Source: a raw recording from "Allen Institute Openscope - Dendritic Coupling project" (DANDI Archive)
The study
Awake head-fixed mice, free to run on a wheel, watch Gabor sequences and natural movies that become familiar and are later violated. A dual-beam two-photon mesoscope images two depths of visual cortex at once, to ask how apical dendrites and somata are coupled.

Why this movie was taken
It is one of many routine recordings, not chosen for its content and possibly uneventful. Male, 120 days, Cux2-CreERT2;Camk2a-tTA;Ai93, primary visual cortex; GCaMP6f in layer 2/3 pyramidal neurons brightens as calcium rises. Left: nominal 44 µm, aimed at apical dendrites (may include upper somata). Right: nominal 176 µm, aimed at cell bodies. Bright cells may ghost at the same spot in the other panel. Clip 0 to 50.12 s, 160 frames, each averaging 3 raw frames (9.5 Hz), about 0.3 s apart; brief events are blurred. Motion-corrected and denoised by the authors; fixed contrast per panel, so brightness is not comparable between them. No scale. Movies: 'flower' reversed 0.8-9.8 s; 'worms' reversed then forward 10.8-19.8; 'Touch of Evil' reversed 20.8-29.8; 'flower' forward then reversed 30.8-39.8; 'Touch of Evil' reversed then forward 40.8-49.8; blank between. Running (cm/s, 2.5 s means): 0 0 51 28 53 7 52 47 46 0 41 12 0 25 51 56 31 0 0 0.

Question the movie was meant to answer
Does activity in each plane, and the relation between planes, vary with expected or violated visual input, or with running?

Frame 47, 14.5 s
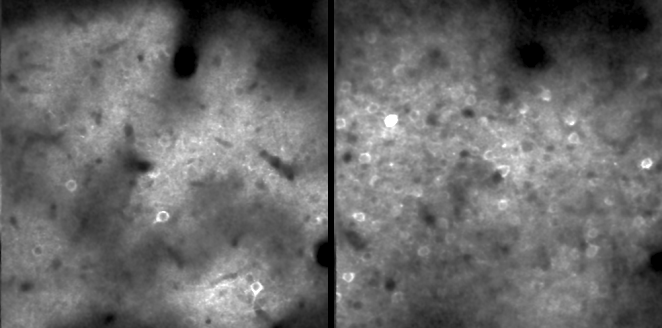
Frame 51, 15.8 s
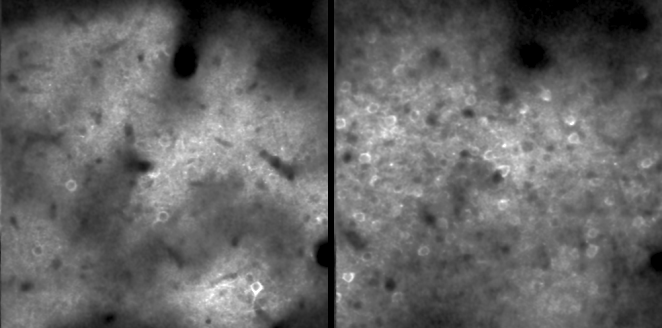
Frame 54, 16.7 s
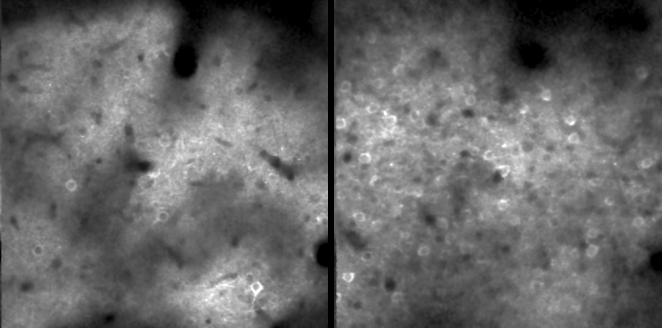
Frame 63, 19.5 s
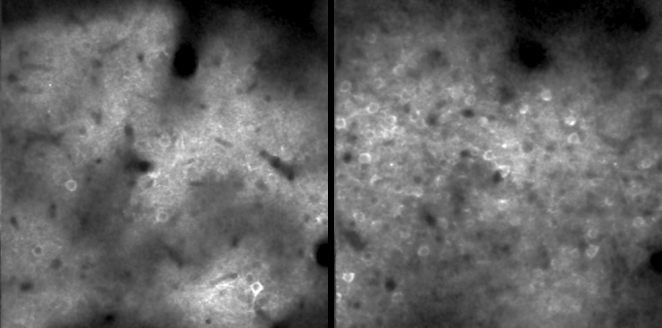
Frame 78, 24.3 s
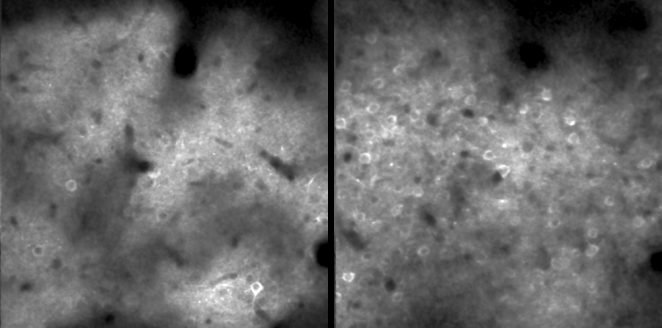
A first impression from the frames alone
A neuron fires in the gaps between movies, and offset, anticipation, running and preceding content are all still possible causes. Seen: the same soma begins firing just after the movie endings at 9.8, 19.8 and 39.8 s and is silent at 29.8 s; a small companion joins it in the first two. Readings: (a) an offset or luminance-step response; (b) anticipation of the next movie, since movies start every 10 s and are familiar; (c) an offset response enabled by running, since the silent blank is the only one of the four reached at low speed. A further confound is that the silent blank is also the only complete one that follows 'Touch of Evil', probably a darker film, so the brightness step may differ. The last blank also follows 'Touch of Evil' with the mouse still, but only about 0.3 s of it is recorded.

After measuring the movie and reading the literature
A neuron fires when movies stop, across weeks
One nerve cell in one mouse's visual cortex fired in 7 of 12 complete pauses between films, and very little during the films, in three recordings spread over 27 days; whether running, the film just seen or expectation decides when it fires could not be settled.

What decides when this cell fires could not be settled: full-session traces, film brightness, pupil, fine running speed and variable blanks are not available.

What is seen is firm. One layer 2/3 cell body in the deep plane stays near baseline through five films and lights up after three of four completed endings, at 9.8, 19.8 and 39.8 s but not 29.8 s. The transients fill the soma, the surrounding tissue barely changes and residual shift is at most 0.2 pixel. Averaging, denoising and clipping affect timing and amplitude, but would not put soma-shaped transients of 1-2 s into blanks. This clip alone is weak evidence of locking (p = 0.056).

The same mouse's two other movies show the same field. Anatomy with the cell masked out predicts its position, and blind detection had found a cell there firing at 0.3, 10.1 and 40.3 s, and at 0.3, 20.5 and 40.3 s: all blanks. Those two sessions, not used to choose the cell, give p = 0.010. Altogether it fires in 7 of 12 complete blanks between films and 2 of 3 opening blanks; one small event falls inside a film. It is very probably one neuron over 27 days. None of 451 cells in three other mice did this with three events, but those mice hardly ran, so they are not a fair control.

It fired in 8 of 8 blanks while running and 1 of 7 while still; after 'flower' or 'worms' in 6 of 6, after 'Touch of Evil' in 1 of 6. The two factors are confounded and only two blanks separate them: it fired once still after 'worms', once running after 'Touch of Evil'. Strict versions of either rule fail; a joint influence is plausible, not shown.

Some measurements go against a simple offset response. Three of seven rises come about 0.7 s into the 1 s blank, and the trace is slightly raised before all seven firing blanks but none of the five silent ones. State, weak anticipation or denoising could do this. In-film correlation with running changes sign between sessions, and a faint brightening in the last frame falls in a still blank.

Mechanism (OFF response, release from suppression, expectation) is untested. The nearest paper opened, PMC10849505, already reports layer 2/3 cells active about 300 ms after gray onset and others ramping to its end, both before training. What is left as new is following one such cell for weeks with natural movies, and the tentative running and film dependence. The claim covers one cell in one mouse.

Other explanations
1. Anticipation of the next film. For: raised trace before 7 of 7 firing blanks, 3 of 7 late rises, fixed 10 s cycle. Against: 4 of 7 half-rises within 0.4 s of film end; 5 of 12 equally predictive blanks silent; similar gray ramps exist before training in print. Not excluded. About 25%.
2. Running strictly required. For: 8/8 against 1/7. Against: response at 40.3 s in 15985288 at 0 cm/s, weak one in frame 160. About 15%.
3. Preceding film or luminance step alone. For: 6/6 after flower or worms, 1/6 after Touch of Evil. Against: full response after Touch of Evil while running (15985216, 40.3 s). Film brightness not measured. About 15%.
4. Chance alignment. Main clip p 0.056; unselected sessions p 0.010. About 4%.
5. Motion, crosstalk or screen light. Confined to a soma, no shift, neighbours unchanged. Under 1%.
6. Different cells in the three sessions. Depths 170-185 um and shape differ; position agrees. About 6%.

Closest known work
NEAREST: PMC10849505 (opened). Same: mouse V1 layer 2/3 two-photon; a subpopulation active about 300 ms after gray onset and another ramping to the end of the gray, both present before training and largely unchanged by it. Differs: gratings, 800 ms gray, cells not tracked across days; running or film dependence not found in the passages read. Left as new: one such cell followed across 27 days with natural movies, with a tentative running/film dependence.
PMC13496207 (opened). Stimulus-inhibited cells active in gray intervals, also in naive mice, attributed to recovery. Differs: brief audiovisual stimuli, stationary platform.
PMC11289260 (opened). Locomotion alters dynamics after stimulus offset. Differs: Neuropixels, dot fields.
PMC5289925 (opened). Locomotion modulation stable over weeks; not about offsets.
PMC8397750 (opened). Touch of Evil across weeks; blank responses not described in passages read.
PMC7043888 and PMC9072422 (abstracts only).

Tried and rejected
Population gap effect: 7 of 64 onsets in gaps against 6.0 expected in the main movie; not a field-wide burst. rec_15984928 has 29 against 11.1, but no cell there fires only in blanks, and neighbouring detections are not independent. Other cells: companion and follower are not blank-specific elsewhere. Two-event blank-only cells also occur elsewhere (1 more in 15985288, 2 more in 15985216, 1 each in two other mice), so only the three-event criterion and the recurrence stand out. Any-phase shift test uninformative, because intervals are preserved. Running inside films does not drive the cell: 1 non-tail frame with z above 4 in 164 running in-film frames. Processing: averaging 3 raw frames blurs onsets by 0.3 s, and the authors' denoising may smear activity in time and could produce part of the pre-blank rise; gamma and clipping distort amplitude. None would place isolated soma-shaped transients of about 1-2 s in blanks. Each clip is a 50 s excerpt of about an hour, so the blank preference may not hold over the session.

